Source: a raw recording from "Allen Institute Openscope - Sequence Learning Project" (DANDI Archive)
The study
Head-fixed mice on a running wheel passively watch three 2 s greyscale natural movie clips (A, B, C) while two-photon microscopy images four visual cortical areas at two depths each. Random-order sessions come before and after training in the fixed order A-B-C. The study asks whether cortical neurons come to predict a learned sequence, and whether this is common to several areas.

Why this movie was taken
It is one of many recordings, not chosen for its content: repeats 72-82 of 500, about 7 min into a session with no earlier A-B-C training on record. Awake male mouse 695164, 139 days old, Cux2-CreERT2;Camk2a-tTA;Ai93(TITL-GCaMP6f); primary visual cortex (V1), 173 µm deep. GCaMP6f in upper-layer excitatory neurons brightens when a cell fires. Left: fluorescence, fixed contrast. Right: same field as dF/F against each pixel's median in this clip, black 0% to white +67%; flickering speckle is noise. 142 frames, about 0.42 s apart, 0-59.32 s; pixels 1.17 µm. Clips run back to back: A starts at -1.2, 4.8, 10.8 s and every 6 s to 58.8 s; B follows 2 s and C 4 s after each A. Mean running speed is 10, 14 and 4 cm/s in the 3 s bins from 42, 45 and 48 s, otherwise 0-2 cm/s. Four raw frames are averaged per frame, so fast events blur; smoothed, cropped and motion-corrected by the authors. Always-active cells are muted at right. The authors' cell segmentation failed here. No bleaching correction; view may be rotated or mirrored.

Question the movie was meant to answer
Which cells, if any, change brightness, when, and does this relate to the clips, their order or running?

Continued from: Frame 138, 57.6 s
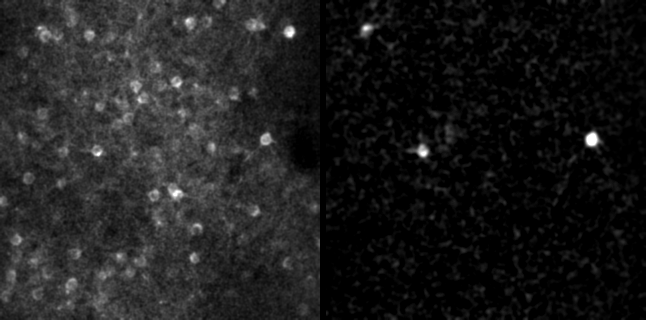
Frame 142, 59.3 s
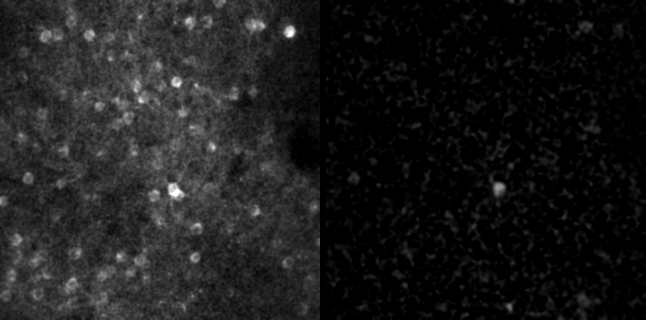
Layer 2/3 winds down through late C and is nearly silent as A begins. The right-side soma beside the vessel-like gap loses almost all its signal by 58.1 s, as it did after 45.9 s, which fits a brief burst followed by rapid calcium clearance. The mid-left cell fades more slowly, perhaps with a few more spikes. Two upper-right somata brighten weakly at 58.1 s, then the left-side and another upper-right soma at 58.5 s, 1.7 s into C. No clear transient remains at 58.9 s, so the upper-central cell again fails to respond at A onset. At 59.3 s, 0.5 s into A, one soma of a tightly apposed central pair brightens moderately.

Across these repeats, cells fire briefly and skip many trials, but they return at their own clip phases: late B and late C for the upper-left cell, 0.5-0.9 s into C for the bottom-left, right-side and mid-left cells, 1.2-1.3 s into B for the lower-left one, while the middle of A drives almost nothing. The population therefore follows the clips. Firing was densest around the run, which one bout cannot prove to be locomotor gain, and the fixed order cannot by itself test prediction.

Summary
Layer 2/3 excitatory neurons of V1 combine visual, feedback and behavioural input and fire sparsely. Spikes admit calcium, which brightens GCaMP6f in the soma and, in strong bursts, in dendrites. At 0.0 s no soma stood out above its median. Up to 42 s only one or two sites were active per frame on average, in brief flares during B, C and the first moments of A, including dendrite-filling bursts at 9.7 and 32.0 s. The stretch 0.5-1.5 s into A was nearly silent in every repeat.

Firing was densest around the run, averaging about nine active sites per frame at 42-48 s and peaking near nineteen at 45.4 s: a lower-left-edge burst with dendrites at 42.5 s, a left-side neuron with a long dendrite at 44.2 s, and the most extensive burst, in a lower-right neuron, at 45.9 s. That cell's dendrites shrank by 46.3 s and its soma was near baseline at 47.5 s, when mid-A silence returned despite the fast-running bin. Firing revived from 48.4 to 50.1 s at low speed, became intermittent, and was nearly absent by 58.9 s. One cell of a central pair brightened at 59.3 s.

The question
Largely answered for the clips. Many cells brighten for 0.4-2 s, and the population repeats itself with the 6 s sequence: activity correlates with itself at 6 s (r about 0.18, and as strongly while the mouse was still), 12, 18 and 24 s, but not in between. The same field in a random-order session three days earlier shows no such peak (at most 0.03). An upper-left soma fired late in every B, weakly in some, and late in C in several repeats. A bottom-left cell fired 0.5-0.9 s into C in five repeats, a right-side cell at 0.8-0.9 s into C at 15.6, 33.7, 45.4 and 57.6 s, and a lower-left cell 1.2-1.3 s into B at 2.1, 8.0 and 50.1 s. In other work, nearly all V1 neurons are movie-tuned, also in immobile mice (PMC10619982).

Running: activity and speed rise together in this clip, and one lower-right neuron fired strongly only during the run, but there is a single bout, a small focus change accompanied it, and strong bursts recurred at 4 cm/s. In the random-order session, similar speeds did not reliably raise firing in these cells. Locomotor gain is plausible, as V1 activity rises with running in other work (PMC8967903), but unproven.

Order: the clip alone cannot test prediction. In the random-order session, however, the upper-left cell fired late in C in five of six presentations, whether grey, A, B or C followed, and late in B before grey or another B; the right-side cell likewise fired 0.6-1.0 s into C after B, C or grey. For these cells, visual drive is sufficient and anticipation is not needed. The other cells remain untested.

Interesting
1. Dendrites lose signal before the soma (44.2-44.6 s, 45.9-46.3 s). This could reflect faster calcium clearance in thin processes or weaker continued spiking. I am confident of the pattern but unsure of the cause, and refocusing could contribute; the brightest somata are clipped, so their own decay is hidden. Faster imaging with simultaneous cell-attached recording would separate them.

2. Cells keep precise clip phases but skip repeats: the lower-left cell was silent for six Bs between 8.0 and 50.1 s, then returned at the same phase. Eye position, arousal, adaptation or inhibitory competition could gate it. I am fairly sure of the pattern, not of any mechanism. Eye tracking and all 500 repeats would test it, with interneuron silencing as a second step.

3. Two somata, one upper-right and one of the tight central pair, stay bright and filled to the centre throughout, varying by no more than about 15%, and the same cells were bright three days earlier and four days later. That steadiness favours indicator in the nucleus over persistent firing, though near-saturated pixels could hide increases. In other work, nuclear filling counts as a sign of cytomorbidity (PMC4177405). I am moderately sure. A nuclear marker, a z-stack and cell-attached recording would decide.

